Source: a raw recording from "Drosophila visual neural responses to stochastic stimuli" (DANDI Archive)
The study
The authors alter ion channel expression in single cell types of the fruit fly motion-detection circuit and ask how the timing of excitatory and inhibitory inputs sets the speed tuning of direction-selective T4 (light-edge) and T5 (dark-edge) cells.

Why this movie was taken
It is one of many sessions, collected to compare manipulated flies with controls. This female is a genetic control, going by its label: a slo RNAi transgene with no target cell type (T4T5_GC6f_SloRNAi). T4 and T5 in the optic lobe of the living fly carry GCaMP6f, brighter when calcium rises; two-photon imaging, 930 nm excitation. Left panel: fluorescence at fixed contrast. Right panel: dF/F against each pixel's 25th percentile in this clip, -36.4% (black) to +477.4% (white), dim pixels damped. The clip is the first 780 of 12762 raw frames, 4 averaged per frame: 195 frames, 0 to 59.69 s, assuming 13 Hz (the series header says 3 Hz, taken as an error). Smoothed by 1 px, enlarged 2x. Visual stimuli were used, but what was shown and when is not stored. Scale and orientation are unknown. Frames appear already motion-corrected, so black margins and jumps can occur; horizontal stripes or uniform flicker are probably stray stimulus light. Bleaching is uncorrected.

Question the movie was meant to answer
Does calcium in T4 and T5 cells of this control fly change during the session, and if so where and when?

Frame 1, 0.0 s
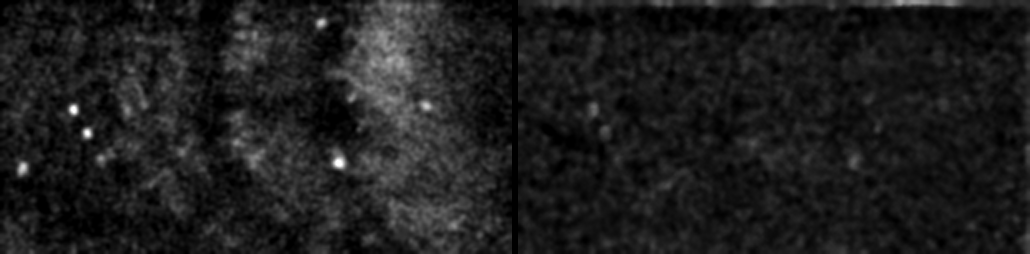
T4 and T5 cells are resting near their calcium baseline as the clip opens: dF/F is low and grainy across the tissue, including the close-up, with no patch or layer standing out. The bright strip along the top margin is probably a motion-correction edge.

These small columnar neurons compute the direction of local motion. From other work, T4 dendrites in the medulla handle light edges and T5 dendrites in the lobula handle dark edges; both send axons to four lobula plate layers, each devoted to one direction. Excitatory and inhibitory inputs from neighbouring points in space arrive with different delays, so the preferred direction depolarises the cell, calcium enters and GCaMP6f brightens. The slo gene encodes a calcium-activated potassium channel that helps shape voltage timing, but with no target cell type its RNAi should be silent here, leaving the circuit's tuning normal.

GCaMP6f fills a broad, diffuse neuropil band and fainter patchy regions, separated by dark gaps that probably hold little labelled tissue. Without a known orientation I cannot assign these to medulla, lobula or lobula plate. A few compact spots are bright in fluorescence but only slightly raised in dF/F, so they could be swollen terminals or autofluorescent granules rather than active cells.

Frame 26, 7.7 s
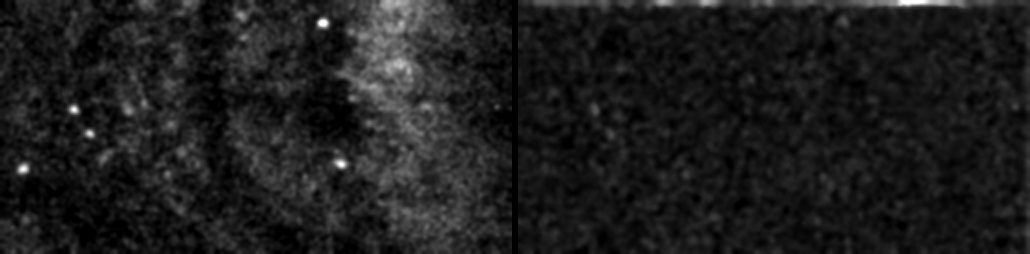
T4 and T5 cells show one brief, weak rise, then stay near their calcium baseline for the rest of these 7.7 s. Around 0.3 to 0.9 s a thin far-side strand, two small spots on the far side near the dark gap and a spot near the top edge brighten together over a slight diffuse lift; they are fading by 1.5 s and near background by about 2.5 s. Several separate sites rising at once is more like a small response, or the tail of one that began before the clip, than noise in single terminals, though a depth shift as scanning starts could do it too. From about 3 s no layer or column of neuropil rises above baseline. Without the stimulus record I cannot separate a silent circuit from a blank screen.

The compact spots vary too, but in opposite directions. The neighbouring pair dims while the spots nearest the top and at the far side brighten, and another beside the pair shows until about 3.5 s, then fades. Slow drift of the brain through the thin focal plane probably explains this better than calcium, because the surrounding neuropil does not change with them.

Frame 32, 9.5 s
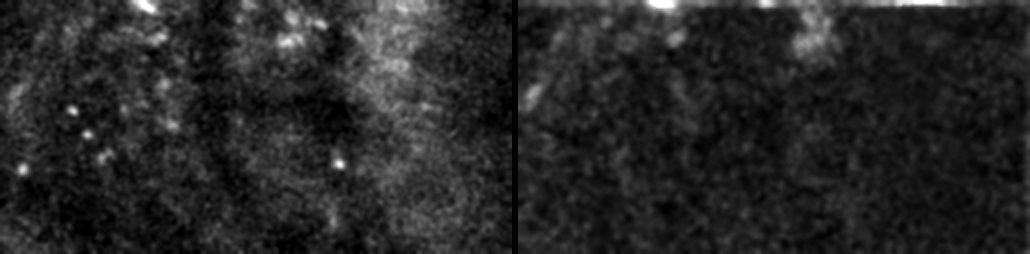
T4 and T5 cells now show their first regional change, probably a local calcium rise. A cluster in the neuropil between the two dark gaps lifts off baseline around 8.6 to 8.9 s, strengthens by 9.2 s and is still raised at 9.5 s. It is patchy, as expected if a few neighbouring terminals or dendrites fill with calcium while others stay quiet. The broad, diffuse band stays flat.

The change comes in sequence. A thin curved process brightens at 8.0 s and fades by about 8.9 s, a fainter patch below the gap comes and goes, and then the cluster, small spots across the gap and a far-side patch rise. A moving edge reaching successive columns of the retinotopic map could produce this order.

A shift in focus could add to it: the compact spot beside the cluster dims as its neighbours brighten. The gaps and most spots hold position, which argues against a large sideways shift but not a small depth change.

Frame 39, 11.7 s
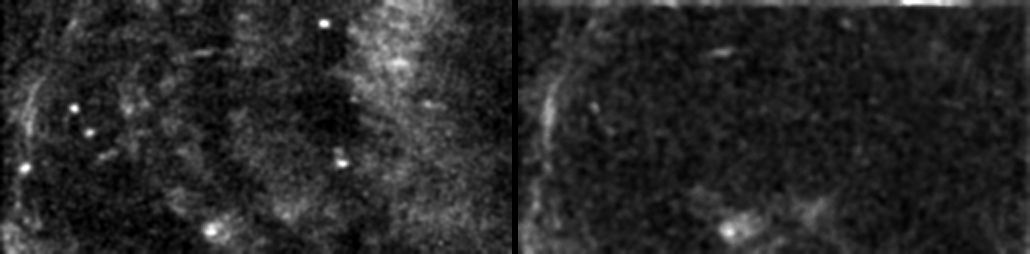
T4 and T5 cells now show a calcium rise that appears to travel through the tissue, strengthening the case for a response to motion. The earlier cluster between the gaps holds to 9.8 s and is back near baseline by 10.5 s, a decay plausible for GCaMP6f once calcium entry stops. Meanwhile a curved, streaky band of processes at the far side lights up. Its strongest part lies at the cluster's end of the band at 10.2 s and farther along by 11.1 s, while the first part fades.

At 11.4 s a new patch begins at the opposite end of the tissue, and by 11.7 s it is bright with a fainter neighbour. This order fits an edge exciting successive columns of the retinotopic map, though stimulus timing is unknown.

The compact spots barely move, so sideways motion cannot explain the sequence; a tilt or depth change could still contribute, especially along the thin band. Most of the broad band rises only slightly, but a patch in its upper part gains about 40% from 9.8 s, so some processes there may be responding as well.

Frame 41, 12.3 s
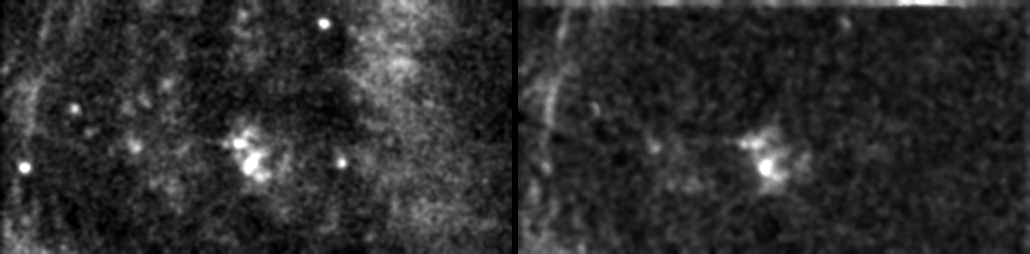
T4 and T5 cells now show their strongest calcium rise so far, and the active zone moves inward. The patch at the tissue's end is mostly gone by 12.0 s, when a branched group of processes lights up farther in, between the two dark gaps. By 12.3 s brightness has shifted to a tight cluster of lobes there, beside the narrow gap, perhaps terminals or dendrites of a few neighbouring cells.

A weaker patch advances the same way alongside it. Two labelled regions sharing one retinotopic order, such as neighbouring layers or neuropils, could do this as an edge crosses the fly's view, though the stimulus is unknown.

The drop at the first patch within 0.3 s is fast for GCaMP6f decay, so a small depth change may contribute. Stable spot positions argue against sideways motion. The far-side band keeps about the same brightness while its strongest part slips back toward the top edge, so the one-way travel I read there is weaker. The broad band lifts diffusely by about a fifth, but so do the label-poor gaps, so stray light or scattered fluorescence probably explains most of that.

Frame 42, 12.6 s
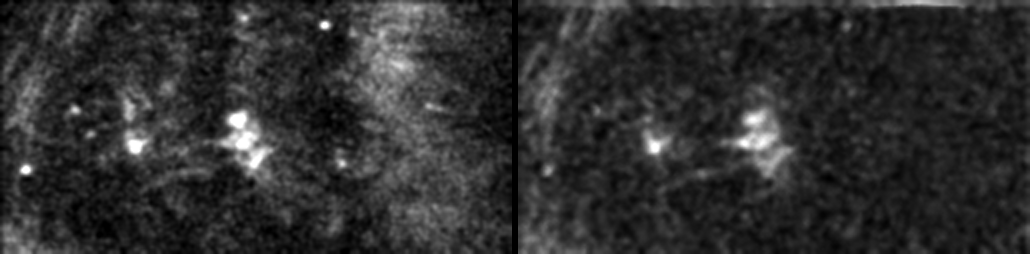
T4 and T5 cells keep their strong calcium rise, and activity moves on to new processes. In the cluster between the gaps, the lobe that was brightest at 12.3 s fades while a new lobe lights up beyond the others, continuing the inward advance. The parallel patch toward the far side does the same: its diffuse part dims as a spot ahead of it, only faint before, becomes bright with short branches. This paired advance strengthens the case for two regions sharing one retinotopic map, probably as a moving edge excites successive columns.

A thin, curved process now appears between the two regions, running toward the cluster. It could be an axon linking dendrites with terminals of the same cells, but I cannot trace it into both.

The far-side band changes from mainly one curved line to several strands, and the compact spot beside the cluster dims, so a depth shift probably contributes. The broad band keeps its even, diffuse lift of about a fifth without any local advance like that of the two regions.

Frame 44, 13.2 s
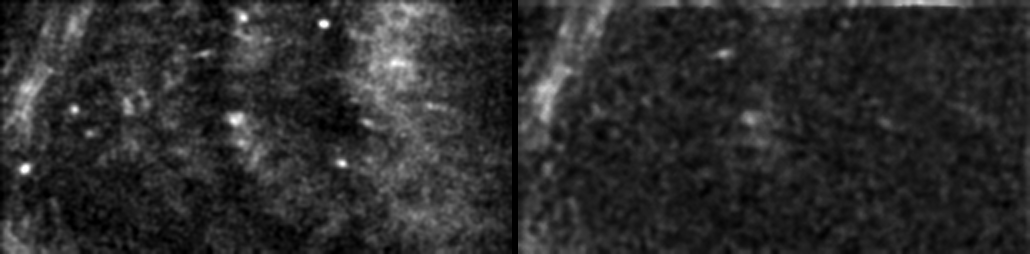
T4 and T5 cells are letting their calcium fall back toward baseline, and the strong episode that began about 11.4 s is ending in sequence. In the cluster between the gaps, the two lobes farther back along the advance drop sharply by 12.9 s, while the leading lobe stays bright and is only faint by 13.2 s. The parallel patch loses its bright spot by 12.9 s as a site just ahead briefly rises, then fades. Since 11.4 s the active zone between the gaps has moved steadily toward the top edge, covering about half the imaged height in under 2 s. This fits a moving edge leaving successive columns, with potassium currents repolarising each cell and calcium being cleared, though none of that is measured here. A small process farther ahead brightens again, but it already flickered at 11.1 to 11.7 s, so I do not count it in the advance. The thin process between the regions fades too.

Focus still complicates this. The compact spot beside the cluster dimmed as activity peaked and now brightens again, and the far-side band strengthens as the lobes fade, so a returning depth shift may exaggerate the fast decay. The broad band is at its highest so far, about a quarter above baseline, but the label-poor gaps rise as well, so this is probably stray or scattered light.

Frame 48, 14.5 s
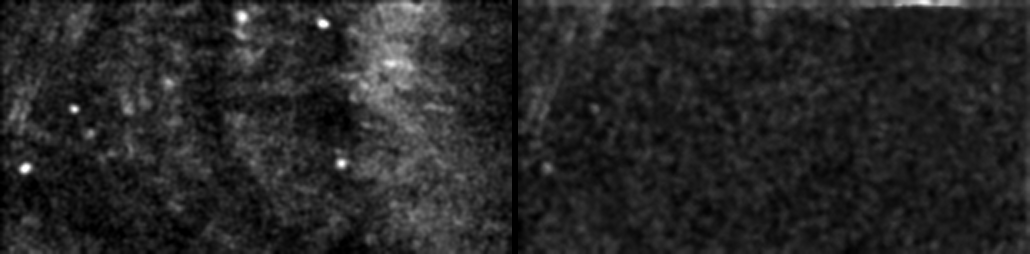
T4 and T5 cells are now returning to calcium baseline across the whole plane, with the far-side band the last to fall. In the cluster between the gaps, the leading lobe is lost in the background by 13.5 s, and the small process ahead fades by 13.8 s. The band peaks at 13.5 s, after the cluster has gone, with its brightest part holding its place along the strands. It is weaker by 13.8 s, dims further at 14.2 s and is nearly gone by 14.5 s.

The later peak suggests that these processes belong to another layer or set of columns, perhaps lobula plate terminals, reached later by a moving stimulus. Unlike at 10.2 to 11.1 s, I see no travel along the band this time.

The spot nearest the band flickers, so focus still matters, but most compact spots hold steady while the band fades. Focus alone, which I favoured earlier, now looks less likely. The broad band and the label-poor gaps keep part of their diffuse lift.

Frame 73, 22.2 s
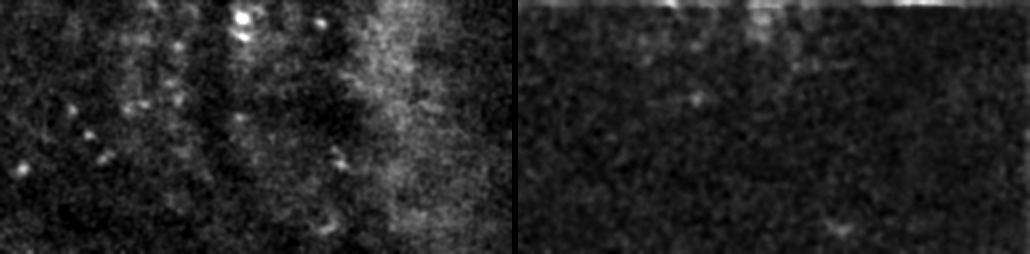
T4 and T5 cells rest near calcium baseline for about five seconds, then a local new rise begins. The far-side band is gone by 15.7 s. At 17.5 to 17.8 s a few thin, scattered processes brighten faintly, and a small far-side patch appears at 19.7 s and is gone by 20.9 s; both are too brief and isolated to call.

From 20.6 s, processes beside the narrow dark gap, near the top edge, lift off baseline. Two compact spots there more than triple their resting fluorescence by 21.2 s and hold that level through 22.2 s, when fainter patches across the gap and an isolated spot beside the lower broad band join them. The diffuse lift around the brightest spots suggests that several neighbouring neurites are filling with calcium. A new stimulus could cause this, but its timing is unknown.

Focus is a serious alternative: by 22.2 s several compact spots have dimmed while new ones appear among the far-side spots. Unlike the 11.4 to 14.5 s episode, this rise shows no clear travelling order. The broad band sinks slowly with the rest of the field.

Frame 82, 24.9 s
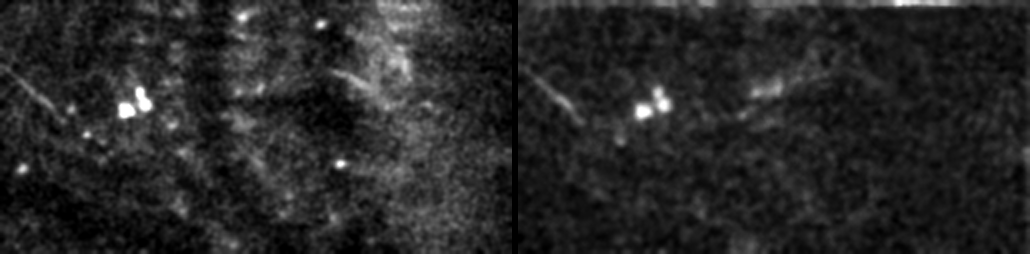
T4 and T5 cells start a second strong calcium episode, this time outlining what look like parts of individual neurons. The diffuse part of the earlier rise is gone by 22.8 s, but the compact spots near the top edge stay high to 24.0 s before they start to fall. The spot beside the lower broad band grows through 23.4 s as a patch appears across from it, at the tissue's lower end. By 24.0 s a lobed far-side cluster lights up with thin processes on either side. It is gone by 24.6 s, when three far-side spots nearer the top edge begin to rise; they are intense by 24.9 s. A far-side process and an arc across the tissue, reaching the broad band's edge, brighten with them.

This repeated layout suggests terminals with connecting neurites, perhaps an axon linking dendrites to lobula plate, in successive retinotopic columns. Activity moves toward the top edge on both sides of the narrow gap, the same way as at 11.4 to 13.2 s, so a moving edge could recruit these columns in turn.

Depth change remains possible, since the spots near the top have dimmed by 24.6 s, but several compact spots hold position. Most of the broad band changes little.

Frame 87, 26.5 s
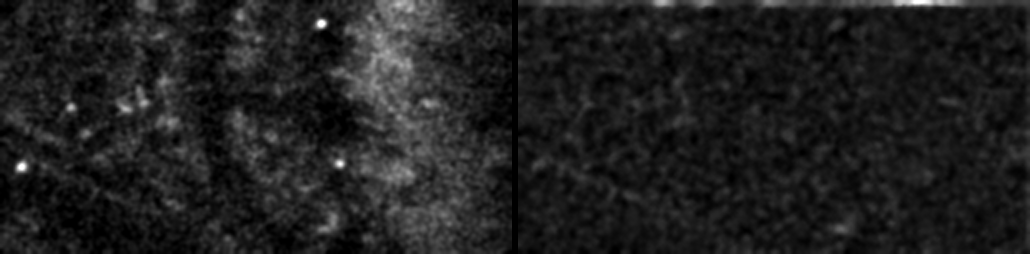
T4 and T5 cells lose their second strong calcium rise almost at once, returning to baseline across the plane within about a second. By 25.2 s the three intense spots have dropped to a weak remnant, the far-side process is only a trace and the arc is essentially gone. The remnant lasts through 25.5 s and is lost in the background by 25.8 s. The fluorescence still shows these spots in place, much dimmer, so they are probably terminals or swellings that stayed in the plane while calcium was cleared and GCaMP6f unbound it. The first drop is fast for GCaMP6f, so a small depth change may add to it; some nearby spots do vary by 26.5 s. The spots near the top edge, raised since about 21 s, complete a slower fall and reach baseline by 25.5 s.

At 25.5 s faint spots appear just beyond the cluster, toward the narrow dark gap, then fade, too weak to call an onward advance. The broad band shows no local response.

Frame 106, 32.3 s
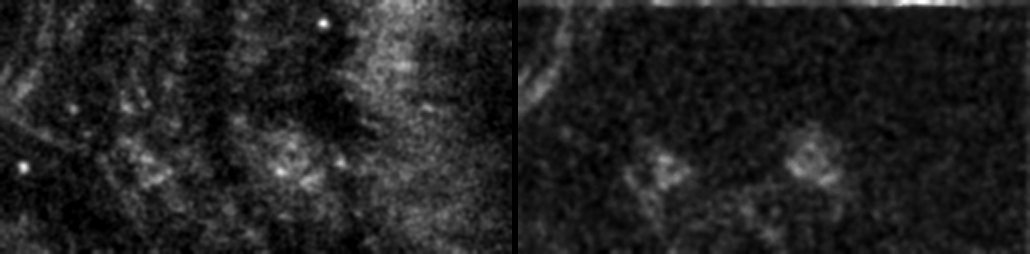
T4 and T5 cells rest near calcium baseline for about five seconds, then begin a third strong regional episode. At 29.5 s a thin process at the far side and a short one at the broad band's edge brighten, but both are near background by 30.5 s, too brief to call a circuit response. dF/F is still low at 31.4 s. By 32.3 s a lobed cluster between the gaps and a separate patch toward the far side are both raised, with fainter activity between them and curved strands bright at the far margin.

Paired activation between the gaps and at the far side, also seen from 11.4 to 14.5 s, supports the idea that these regions share a retinotopic map and receive the same stimulus, perhaps as dendrites and terminals or as two layers. The cells between the gaps are not the same ones, however: this cluster lies farther from the narrow gap than the one at 12.3 s and barely overlaps it, so a neighbouring strip of processes is responding. The rise is too abrupt so far to show a direction of travel.

The compact spot beside the cluster dims again, so a small depth change may contribute. Other spots hold position, and the broad band stays flat, which makes a uniform brightness artefact unlikely.

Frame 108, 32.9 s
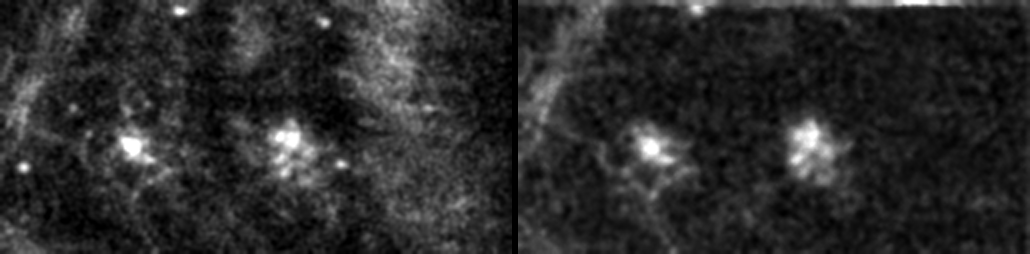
T4 and T5 cells drive their third episode to a much stronger calcium rise, and now it has a direction. In the cluster between the gaps, the lobes toward the top edge were weak at 32.3 s, join strongly by 32.6 s and are brightest by 32.9 s. The far-side patch shifts the same way, ending with one intense compact site, probably a terminal or a few overlapping ones. This matched advance, also toward the top edge as in the second episode, fits a moving edge recruiting successive columns in two regions that share a retinotopic map.

Fine neurites fill with calcium too. One runs from the cluster toward the far-side patch at 32.6 s and is lost by 32.9 s; others branch from the patch, and one curves toward the far-side band. They could be connecting axons, though I cannot trace any end to end.

The spot beside the cluster brightens again as both regions keep rising, so focus alone is unlikely, although a new spot at the top edge suggests some movement. The broad band begins only a small, diffuse rise.

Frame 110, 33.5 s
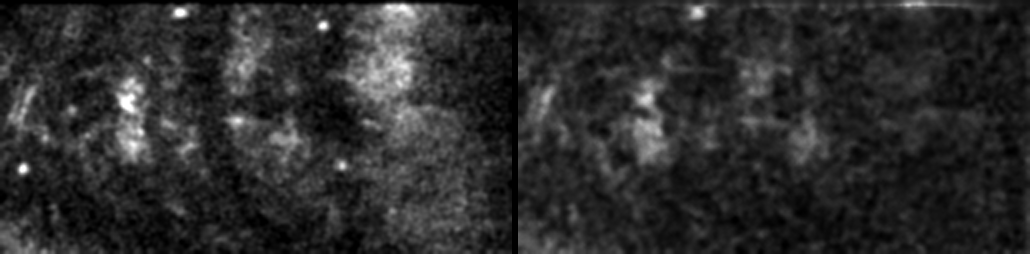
T4 and T5 cells hold their third calcium peak for a moment, then lose most of it, unequally in the two active regions. At 33.2 s the cluster between the gaps is still strong, and the far-side patch has condensed into an even brighter compact site as the neurites around it fade. By 33.5 s the cluster is only a weak remnant, while the patch is dimmer but extends into new lobes toward the top edge. Faint activity ahead of the cluster, begun by 33.2 s, persists, joined by a thin process. The advance toward the top edge therefore seems to continue, weakly, as expected if a moving edge leaves some columns and reaches others.

The cluster's fall within 0.3 s is fast for calcium clearance and GCaMP6f unbinding, and the far-side band thins to strands, so focus may contribute. The broad band's upper part brightens too, by about 30% in one patch and less around it, which could be a real, weaker response diluted by its high resting fluorescence. The compact spots largely hold position, so sideways motion is unlikely.

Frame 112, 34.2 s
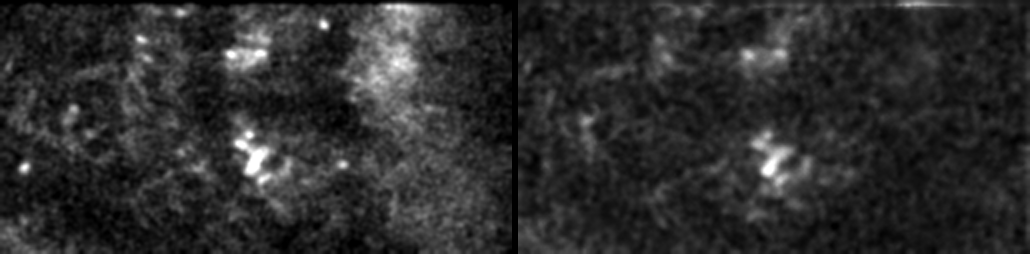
T4 and T5 cells have not ended their third episode: a different set of processes lights up between the gaps while the far-side patch shuts down. By 33.8 s the patch is a weak haze, and a diffuse lift appears beside the narrow gap. By 34.2 s it resolves into intense, branching lobes. These share only about a tenth of their area with the 32.9 s cluster, which is now dim, but most of it with the cluster of 12.3 s. The neuropil between the gaps therefore holds at least two parallel strips that respond at different moments, perhaps neighbouring layers with different direction preferences, or T4 beside T5 processes. Two compact sites also light up nearer the top edge, in the region that was faintly active before.

A single edge moving toward the top edge cannot easily drive both, because the new lobes lie behind that advance. A second edge could do it, for example the opposite-contrast edge of a bar driving T5 after T4, or the reverse; so could a new stimulus.

Weak spots also rise toward the top edge on the far side, partly matching the two sites, but the bright lobes have no equally strong partner there. The dimming of the top-edge spot and far-side strands suggests some depth change; other compact spots hold position. The upper broad band is now raised by about a third.

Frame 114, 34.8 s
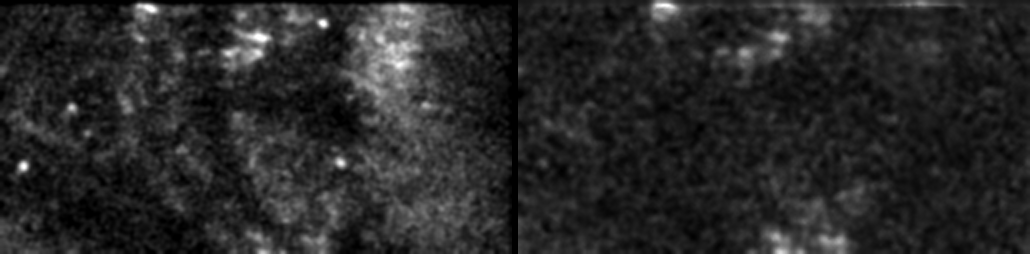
T4 and T5 cells now carry their calcium rise in two opposite directions at once. The lobes beside the narrow gap break up by 34.5 s, with one still bright, as branching patches light up beyond them, away from the top edge, one near the compact spot beside the broad band. By 34.8 s the lobes are back near baseline and activity sits at the tissue's lower end.

Meanwhile the two sites near the top edge persist, the farther-forward part becoming the brighter, and the matching far-side activity moves from a deeper spot to one at the top margin, where motion correction makes brightness less certain.

This favours my second-edge idea: one edge probably still heads toward the top while another recruits columns the opposite way, each in its own strip of processes. An expanding or noisy pattern would also fit, and different direction subtypes of T4/T5 could share this tissue. The compact spots hold position, so sideways motion cannot explain it, though a depth change could exaggerate the rapid loss. The upper broad band stays about a third above baseline, with one patch near 60%, probably a weaker response of its own.

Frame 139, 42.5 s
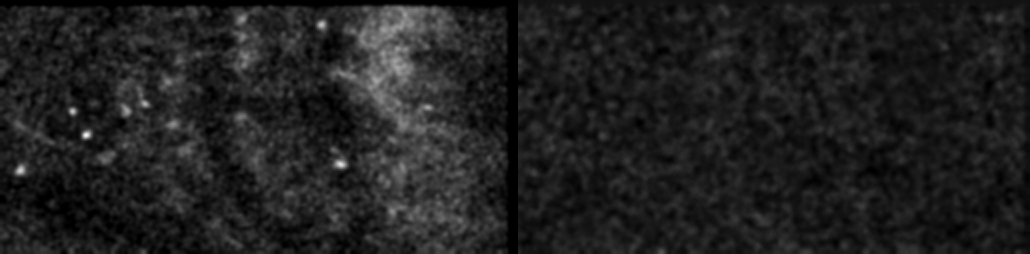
T4 and T5 cells end the third episode, fire one more paired response near the top edge, then rest. By 36.0 s the activity at the tissue's lower end is gone and only faint patches remain near the top edge. From 36.3 s a chain of sites lights up again there between the gaps, and far-side activity steps away from the top edge until 37.2 s, ending in one intense, deeper site. By then the brightest site near the narrow gap has a short tail, like a terminal on its neurite; between the gaps the shift in the same direction is only slight. This pairing again fits two regions sharing a retinotopic map, now with an edge perhaps moving inward from the top. A patch in the upper broad band, climbing since about 33 s, also peaks, at roughly 85% above baseline around 36.6 to 37.2 s.

The sites recover unequally. The gap site is near baseline by 37.8 s, while the far-side one stays raised to 39.1 s and then fades; a thin, curved far-side process shows at 37.5 to 38.2 s. Longer drive or slower calcium clearance could explain the lasting site, and the broad-band patch needs until about 40 s.

By 42.5 s some far-side spots and a thin process along the broad band have sharpened while dF/F stays flat, so a modest focus change need not mimic these strong responses.

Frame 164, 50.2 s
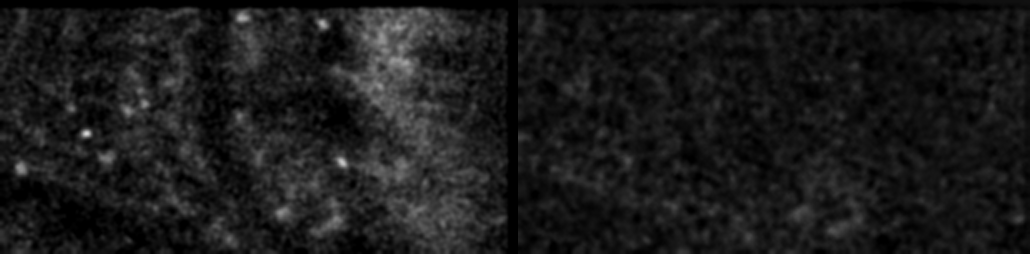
T4 and T5 cells rest until about 45 s, then pass a calcium rise steadily away from the top edge, the reverse of the advance at 11.4 to 13.2 s. At 45.5 s a streak of neuropil between the gaps, in the upper half, lifts with several far-side sites beside it. By 45.8 s far-side spots farther from the top edge brighten; by 46.2 to 46.5 s activity has reached a ring of lobes in the lower half between the gaps. At 46.8 s thin, bright processes there are strongest, and by 47.4 s only a small patch near the lower end, beside the broad band, remains. The active zone crosses about 60% of the imaged height in 1.9 s, as expected if a moving edge excites successive columns in the opposite order; the far-side partner follows only weakly.

A second rise comes after a gap of about a second. From 48.6 to 49.5 s joined compact sites in the lower half are strong, probably terminals or swollen neurites of a few cells, with a smaller neighbour; a long far-side strand rises with them and a spot at the top edge joins briefly. By 50.2 s only dim traces remain. These sites lie behind the point the sweep had reached, so they need another stimulus, a delayed input or a different set of cells.

Focus may add to the changes among far-side spots at 45.5 to 46.2 s, but it would not move activity steadily through the tissue. The broad band stays nearly flat.

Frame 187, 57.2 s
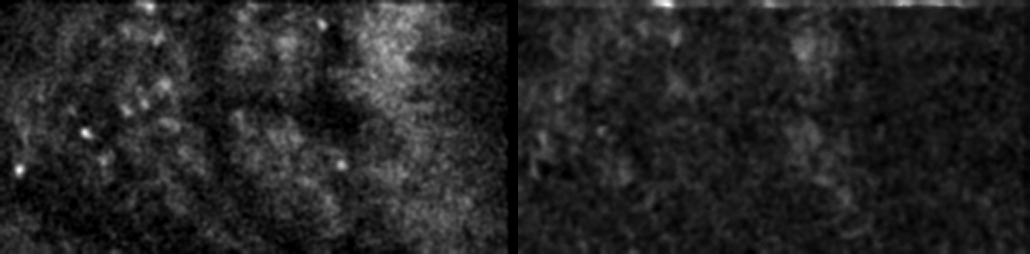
T4 and T5 cells rest for about four seconds, then begin a rise that retraces the one at 8.0 to 9.5 s. The last traces are gone by 51.4 s, and dF/F stays flat through 55.7 s. At 56.0 s a short, thin, curved far-side process brightens, the same one as at 8.0 s, with a few sites in the neuropil between the gaps. Those sites strengthen into a cluster at 56.3 s, brighter than anything there in the first pass, while the process persists. The cluster fades by 56.9 s, and by 57.2 s a patch nearer the top edge lifts with weak, diffuse activity on the far side. Activity between the gaps therefore moves toward the top edge, like an edge crossing the map.

The same sites return in the same order 48.0 s after the first pass, as a repeated stimulus would produce; chance firing or brain drift would not easily do so. This makes calcium the better reading, although the response is modest.

Some movement is still likely at 56.0 s: the compact spot beside the cluster disappears as another appears nearer the wide gap, so that second site's dF/F is probably displacement, and the original is soon back. The top-margin strip is motion correction. The broad band rises only slightly and diffusely.

